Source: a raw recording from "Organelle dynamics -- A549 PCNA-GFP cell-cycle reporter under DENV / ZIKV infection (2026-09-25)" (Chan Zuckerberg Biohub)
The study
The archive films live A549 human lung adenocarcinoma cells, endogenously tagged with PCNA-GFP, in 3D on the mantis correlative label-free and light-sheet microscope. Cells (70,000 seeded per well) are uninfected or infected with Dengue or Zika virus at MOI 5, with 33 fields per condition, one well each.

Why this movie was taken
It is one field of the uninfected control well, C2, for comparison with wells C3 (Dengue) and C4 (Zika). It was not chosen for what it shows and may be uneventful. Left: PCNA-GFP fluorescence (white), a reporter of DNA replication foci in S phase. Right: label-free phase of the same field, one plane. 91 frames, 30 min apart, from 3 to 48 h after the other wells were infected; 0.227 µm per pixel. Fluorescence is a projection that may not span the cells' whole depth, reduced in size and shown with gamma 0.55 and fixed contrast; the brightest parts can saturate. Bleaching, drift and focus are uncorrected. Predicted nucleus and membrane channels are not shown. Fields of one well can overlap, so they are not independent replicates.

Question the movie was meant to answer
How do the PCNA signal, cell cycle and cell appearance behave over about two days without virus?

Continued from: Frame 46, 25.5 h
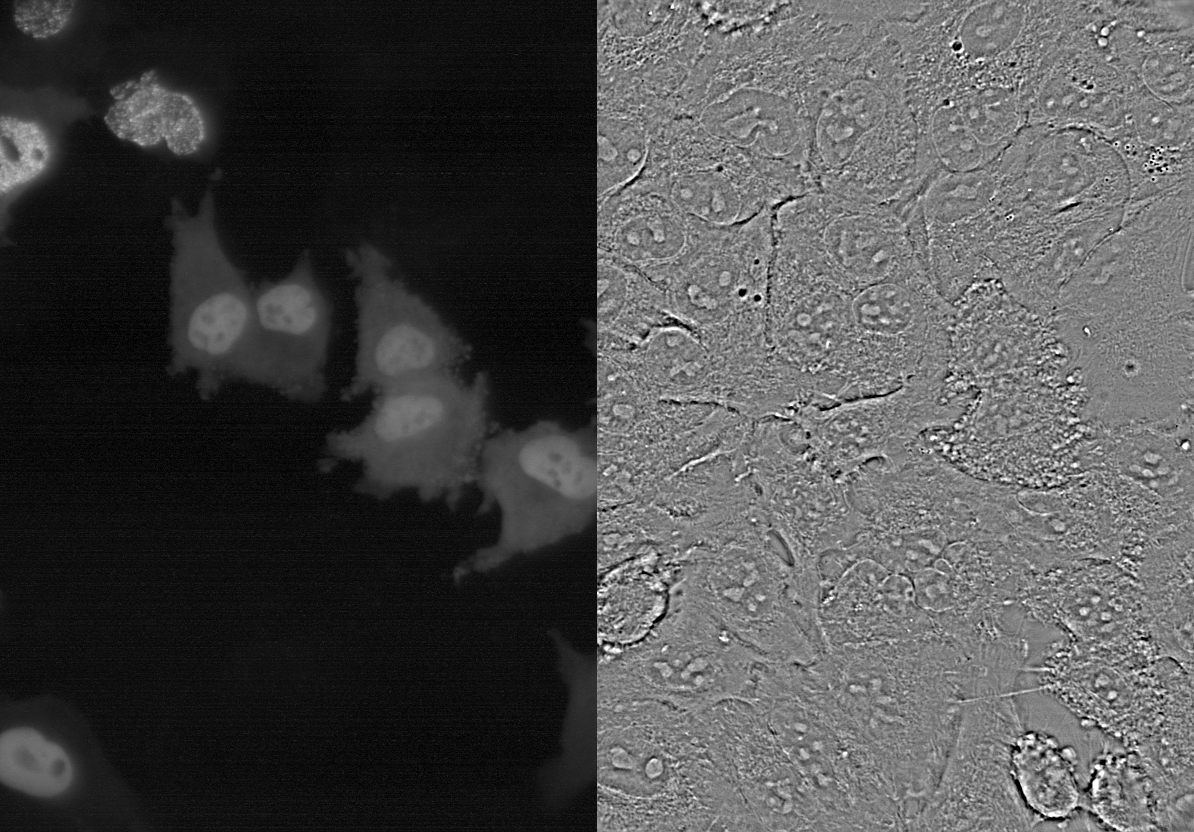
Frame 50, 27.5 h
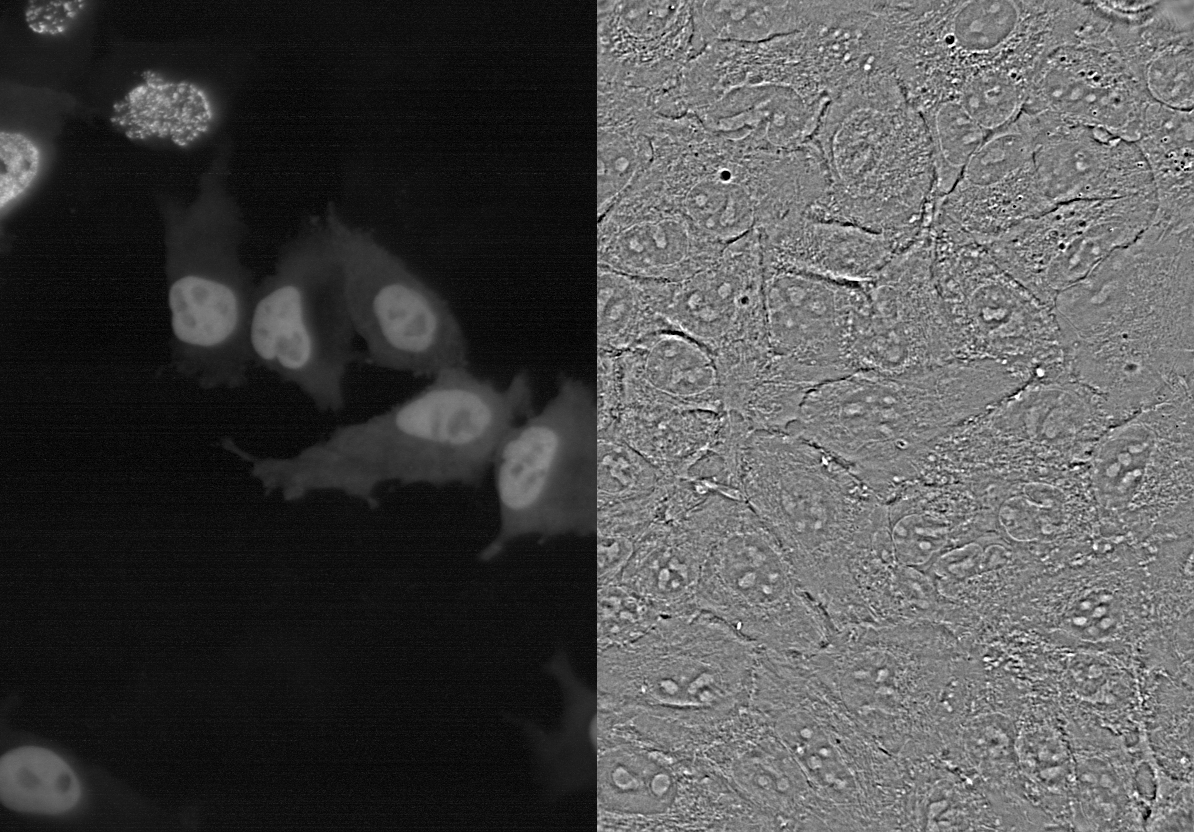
The four new daughters of the central sisters settle into G1 and rebuild their interphase nuclei. Their nuclei enlarge and brighten while the cytoplasmic PCNA fades, probably as import continues and the cells thin by spreading. PCNA stays smooth outside the nucleoli, with no replication foci 2 to 2.5 h after division. The cells also resume migration: their ragged edges smooth out, sister pairs separate, and the lowest daughter polarises into a long protrusion. One nucleus becomes transiently lobed and turns, probably because cytoskeletal forces deform it as the cell reshapes.

The lobed upper-left nucleus moves deeper into S phase. Its fine foci resolve into larger, brighter ones, fitting a shift toward later-replicating domains about 13 h after S onset.

Among cells without detectable reporter, the lower-right daughters respread and close their gap by 27.0 h. The rounded left-edge cell flattens by 26.5 h, consistent with mitotic exit, though the edge hides any division. An upper-central nucleus turns granular with blurred nucleoli by 27.5 h, possibly early prophase.

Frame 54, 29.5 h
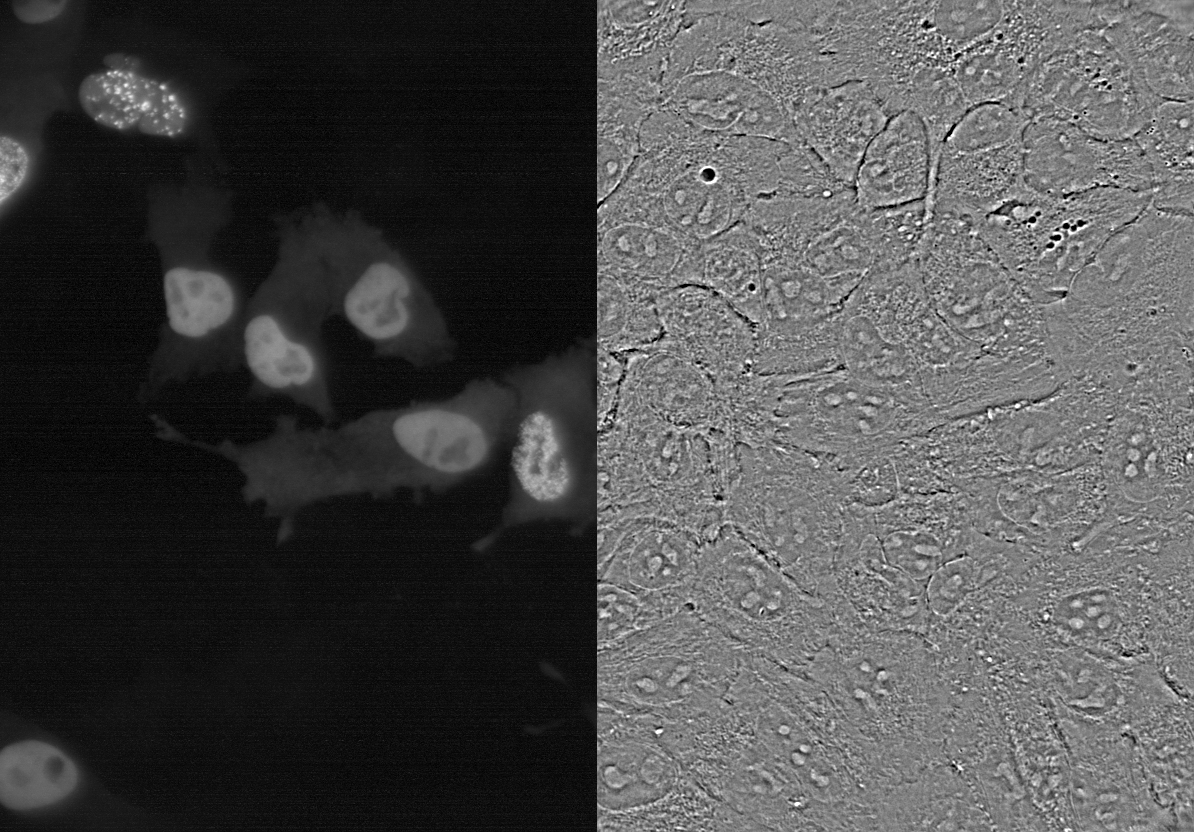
The right-edge cell crosses from G1 into S phase between 27.5 and 28.0 h. Its smooth PCNA becomes densely punctate around dark nucleoli, as clamps are probably loaded at newly fired origins. As it left mitosis at about 23.0 h, its G1 lasted about 5 h, close to the 4 h of two upper-left cells but far from the 19 h of the third. The four central daughters keep smooth PCNA 4 to 4.5 h after division, so they remain in G1 while crawling and reshaping their nuclei.

The upper-left cells are at different stages. The top-edge nucleus loses its foci by 28.0 h, fitting completed replication after about 14 h and entry into G2, although the edge hides part of it. The lobed nucleus reaches late S: PCNA gathers into fewer, larger foci by 29.5 h over a smoother background, probably clamp freed as forks terminate.

The reporter-poor upper-central cell divides, supporting the prophase reading: it is round at 28.0 h, two daughters at 28.5 h, and flattening by 29.0 h. A left-central cell probably follows, with a blebbing pair at 29.0 h that respreads.

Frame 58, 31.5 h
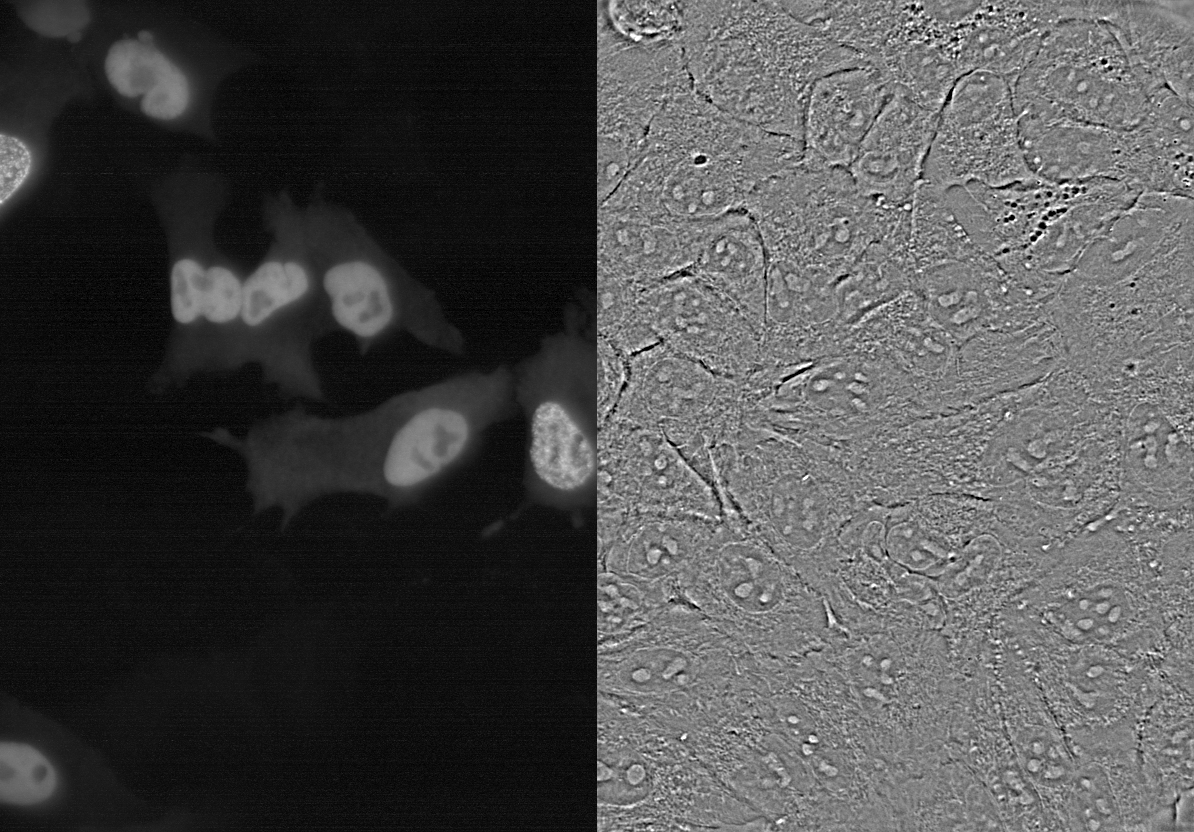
The lobed upper-left cell finishes replicating its genome and enters G2 between 29.5 and 30.0 h. Its bright late-S foci give way to smooth PCNA around dark nucleoli, as the last clamps are probably unloaded. Its S phase lasted about 15 to 16 h, close to that of the central sisters. Its nucleus becomes deeply notched but stays intact at 31.5 h. Its top-edge neighbour, in G2 since about 28.0 h, probably enters mitosis: by 31.5 h it is rounded, with PCNA spread evenly and dimly through its visible part.

The four central daughters remain in G1, now 6 to 6.5 h after division and beyond the roughly 5 h G1 estimated for the right-edge cell. Two of their nuclei come into contact as one rotates and the other develops a cleft. Smooth, confined PCNA fits mechanical deformation rather than division.

The right-edge nucleus keeps its dense, fine foci about 3.5 h into S phase, and the left-edge nucleus is also still replicating.

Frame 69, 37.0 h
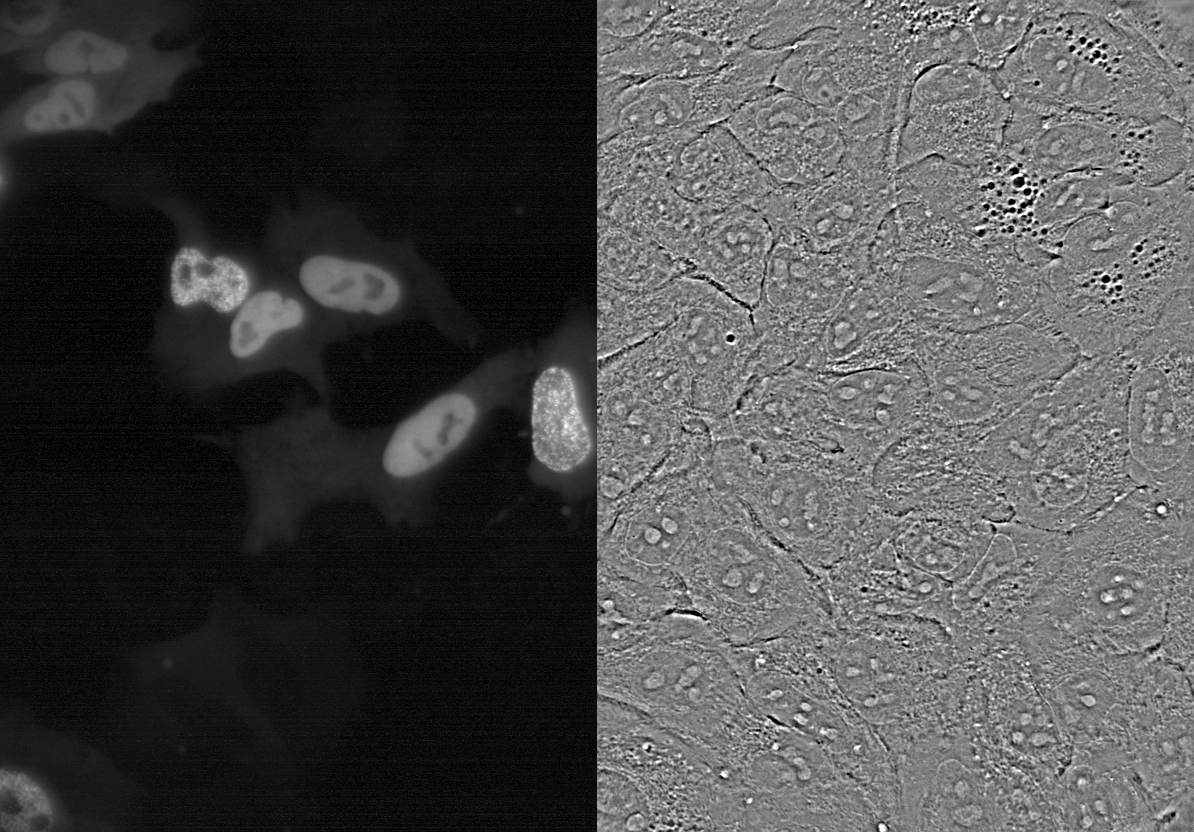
The daughters of the central sisters are no longer in step. The leftmost crosses from G1 into S phase between 34.5 and 35.0 h, when its smooth PCNA becomes densely punctate, ending a G1 of about 10 h. Its sister and both cousins keep smooth PCNA about 12 h after division, so short G1s near 5 h do not represent this population. Varying CDK activity might delay them; crowding could add to it, but a 19 h G1 had already begun in the open culture. The lower-left nucleus also starts replicating between 35.0 and 35.5 h, after keeping smooth PCNA since at least 15.5 h.

The notched upper-left cell enters mitosis: by 32.0 h it is spherical with PCNA spread evenly, and by 32.5 h it is dividing with blebs, after a G2 of roughly 2 h. A deformed nucleus did not prevent mitosis. By 33.0 to 33.5 h three dim, smooth nuclei occupy this corner, two of them its daughters and the third probably from the top-edge cell, now in G1.

The right-edge nucleus has brighter, coarser foci about 9 h into S phase. A reporter-poor cell at the left edge is round with a metaphase-like plate at 36.0 h and has flattened by 36.5 h. Some upper-right cells accumulate dark vesicles, possibly lipid droplets.

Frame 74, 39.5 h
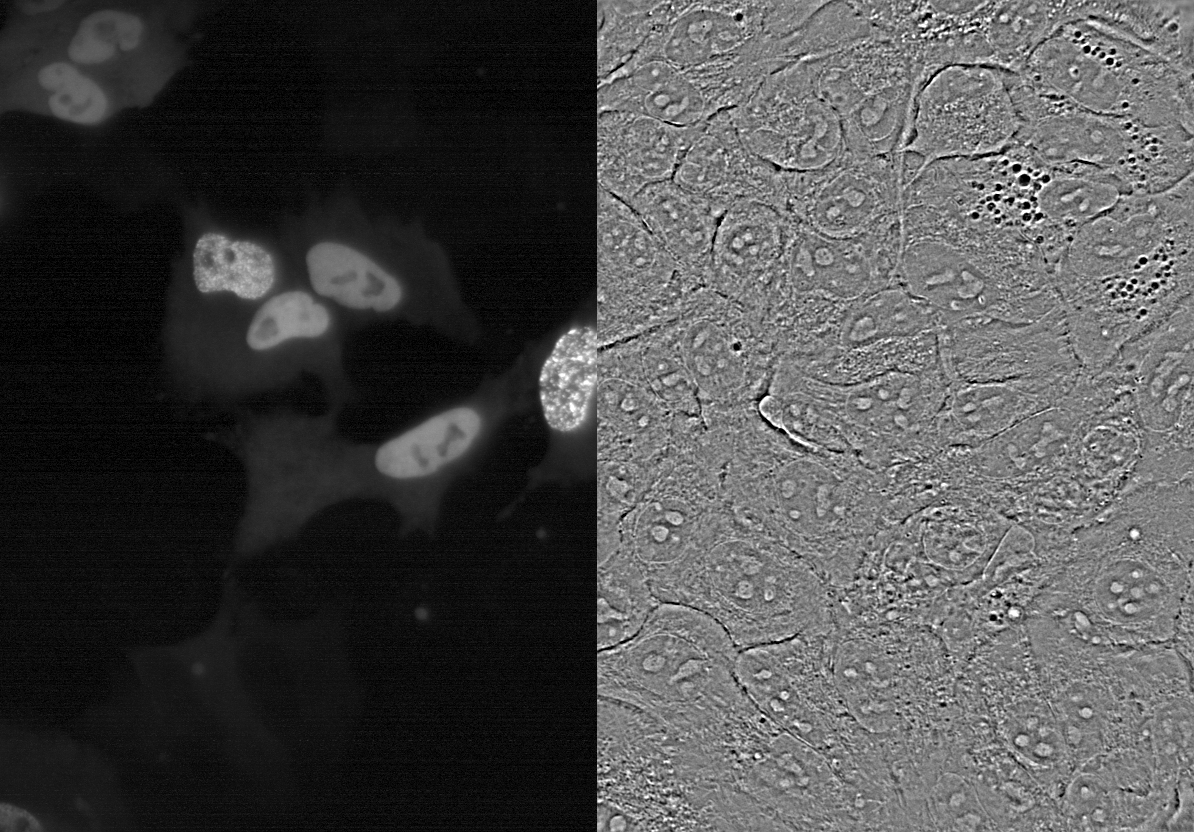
The right-edge cell moves into later S phase, about 11.5 h after replication began. Its many small PCNA foci merge visually into fewer, larger and brighter ones, some along the nuclear rim from 38.0 h. This probably reflects clustered forks copying later-replicating chromatin, including heterochromatin at the nuclear periphery. It has not finished: PCNA is still strongly focal at 39.5 h.

The leftmost daughter of the central sisters, about 5 h into S phase, keeps fine, dense foci while its bilobed nucleus becomes more compact. Its three relatives keep smooth PCNA about 14 h after division, so the split in timing widens. They may be in a long G1 or a temporary quiescence, which PCNA alone cannot separate. The upper-left nuclei also stay smooth, consistent with G1.

Crowding has not stopped division: beside the lower-right daughter, a cell without detectable reporter is round at 37.5 h, two blebbing halves at 38.0 h and flattening by 38.5 h.

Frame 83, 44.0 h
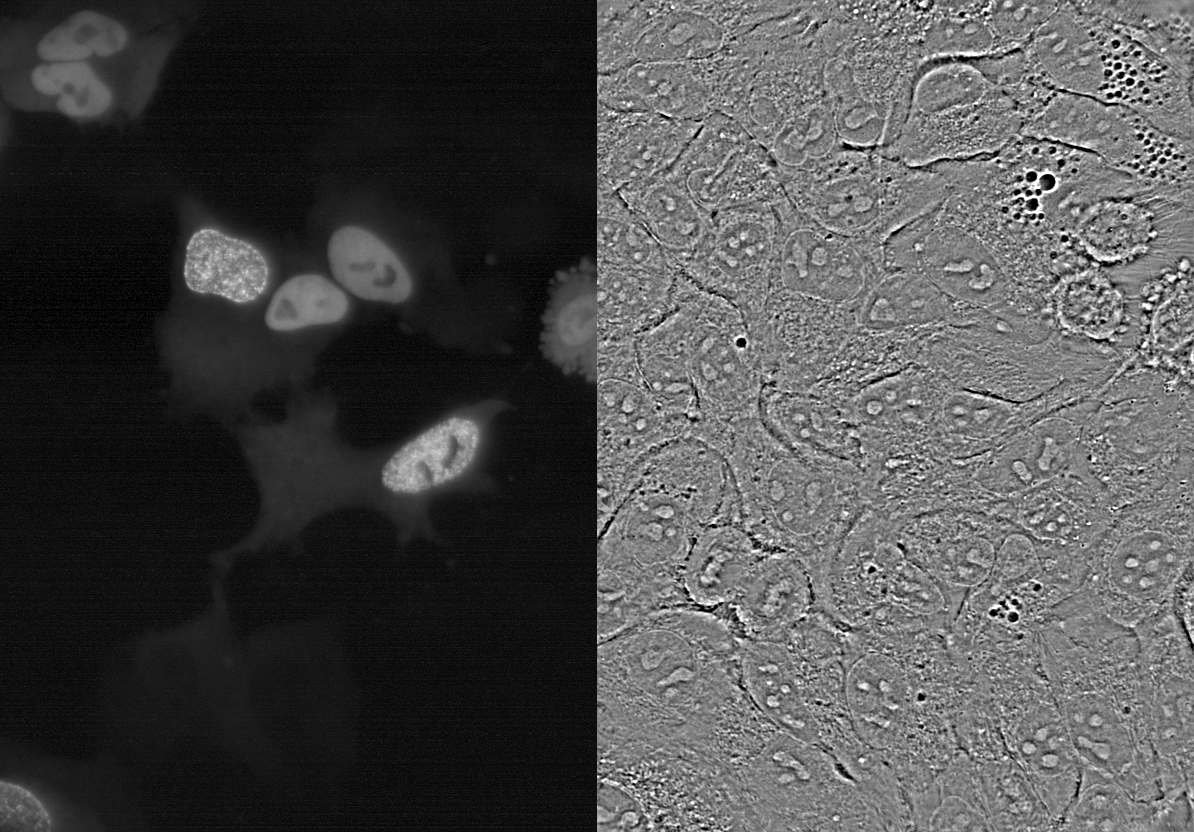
The right-edge cell completes its cycle. Its coarse late-S PCNA foci persist to 40.5 h but are nearly gone by 41.0 h, as the last clamps are probably unloaded. S phase therefore lasted about 12.5 to 13 h and G2 about 2 h. By 43.0 h the cell is round with PCNA spread evenly and dimly, so its nuclear envelope has broken down. At 43.5 h two rounded halves abut at the edge, and at 44.0 h the visible daughter blebs around a brighter reforming nucleus.

The lower-right central daughter enters S phase between 40.0 and 41.0 h, after a G1 of about 15 h, so its delay was not permanent arrest. Sparse foci appear at 40.5 h and are dense by 41.0 h, probably as more origins fire. Its nuclear PCNA had climbed by about a sixth since 30 h, while that of the upper-right daughter, its sister, had fallen by about a tenth. PCNA normally rises through G1 [PMC11311332] and falls in cells leaving the cycle [PMC5464964], so the sister may be quiescent. The leftmost daughter is still replicating 9 h after S onset, and its own sister also stays smooth almost 19 h after division. A nucleus in the upper-left corner has foci by 41.0 h.

Without detectable PCNA-GFP, a cell at upper right, round at 43.5 h, is two blebbing halves at 44.0 h, and a left-centre cell that rounded at 43.5 h is a compact pair, so the crowded layer still proliferates.

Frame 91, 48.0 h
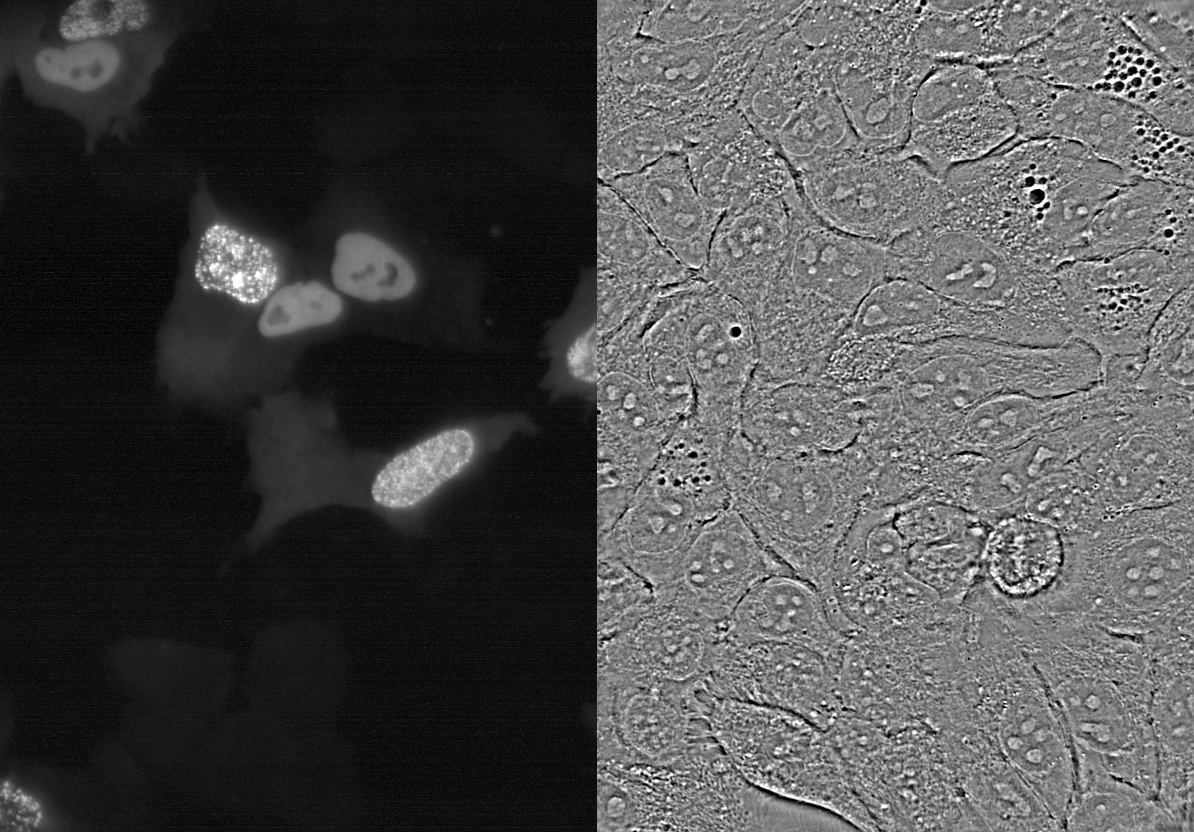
The right-edge daughter re-enters S phase only about 3 to 3.5 h after its birth at 43.5 h. Its nucleus, still smooth at 46.5 h, carries bright PCNA foci by 47.0 h. By contrast, two central daughters keep smooth PCNA about 23 h after division, so G1 (or quiescence) varies far more than S or G2. Each has a sister that has entered S phase, so the choice is made within sister pairs. The upper-left pair splits the same way: one starts replicating between 46.0 and 46.5 h, about 14 h after birth, while its sister stays smooth.

The leftmost central daughter reaches late S about 13 h after onset: its PCNA gathers from 46.0 h into fewer, much brighter clusters, probably heterochromatin replication. The lower-left nucleus coarsens too, about 12 h after its onset. The lower-right daughter, about 7 h in, keeps dense, finer foci. Its nucleolar voids fade, perhaps because nuclear rotation overlays foci on them in projection.

Cells without detectable reporter are still dividing. A bottom cell contracts at 46.5 h and is a blebbing pair at 47.0 h; a lower-left one with a metaphase-like plate at 47.0 h is a pair at 47.5 h; another is round with a plate at 48.0 h. Without virus, this crowded layer still cycles, although dark vesicles appear in more cells.

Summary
A549 cells copy their genomes by loading PCNA clamps onto DNA, then divide and respread. The central sisters cycled nearly in step. Smooth nuclear PCNA became punctate at 3.5 to 5 h, coarsened by 17 to 19.5 h and evened out by about 20.5 to 21.5 h as replication ended. G2 took 3 to 4 h, and both cells divided by 25.0 h, when PCNA spread through the cell and then returned to rebuilt nuclei. Their four daughters diverged: one from each pair entered S phase, at 35 h and 40.5 h, while both of their sisters kept smooth PCNA to 48.0 h, about 23 h after division. The right-edge cell left mitosis at about 23 h, replicated from 28 to 41 h and divided by 43.5 h; its visible daughter had replication foci by 47.0 h. Meanwhile, spreading and division closed the gaps by about 22 h, and cells without detectable reporter kept rounding and dividing in the crowded layer. One of them, probably binucleate, split into three at 14.5 h.

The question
The movie answers it partly. It clearly shows PCNA cycling without virus: even at 3.0 h, in late-S clusters at 18.0 h, back in four daughter nuclei at 25.5 h, and in mixed states at 37.0 and 48.0 h. Phase shows an open culture becoming confluent while division continues, including a metaphase-like cell at 48.0 h. Only about a dozen and a half nuclei, many related, have readable PCNA, 30 min sampling misses mitotic steps, and the edge hides some lineages. Smooth PCNA cannot by itself separate G1, G2 and quiescence. One field gives no population rates and, without the infected wells, no measure of a viral effect. Abnormal divisions and vesicles occur here without virus, so neither should be read as a viral effect alone.

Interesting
1. G1 ranges from about 3.5 to 5 h in some cells to 10, 15, 19 and over 23 h in others. Three sister pairs split, one replicating while the other stays smooth, and the 19 h G1 began in open culture, so crowding is not the whole cause. Sisters also diverge in other cells with tagged endogenous PCNA [PMC5464964]; unequal DNA damage or CDK activity could set this. The spread is clear; the cause is unknown. Test it with a CDK2 sensor and p21 staining in tracked sisters at several densities.

2. S phase lasted about 16 h in the central sisters and 12.5 to 13 h in the right-edge cell, against about 7 h in HeLa cells [PMC11311332]. Two cells in another field of this well took about 12 to 13 h, so it is not one clone. Replication stress from light or the PCNA tag is possible. The durations are fairly sure; the cause is a guess. Compare light doses and untagged cells using EdU pulses and γH2AX.

3. A probably binucleate cell divided into three, and a replicating nucleus budded off small lobes that kept their own foci. A three-way division is also likely in another control field. The three bodies are clear; the spindle is not seen. Label centrosomes and chromosomes, and follow the progeny.

4. Large dark vesicles, sparse at 25.5 h, cluster in some cells by 37.0 and 48.0 h. They may be lipid droplets or lamellar bodies responding to density or ageing medium. Accumulation is fairly sure; identity is not. Test with BODIPY and ABCA3 labelling, medium changes and varied seeding density.

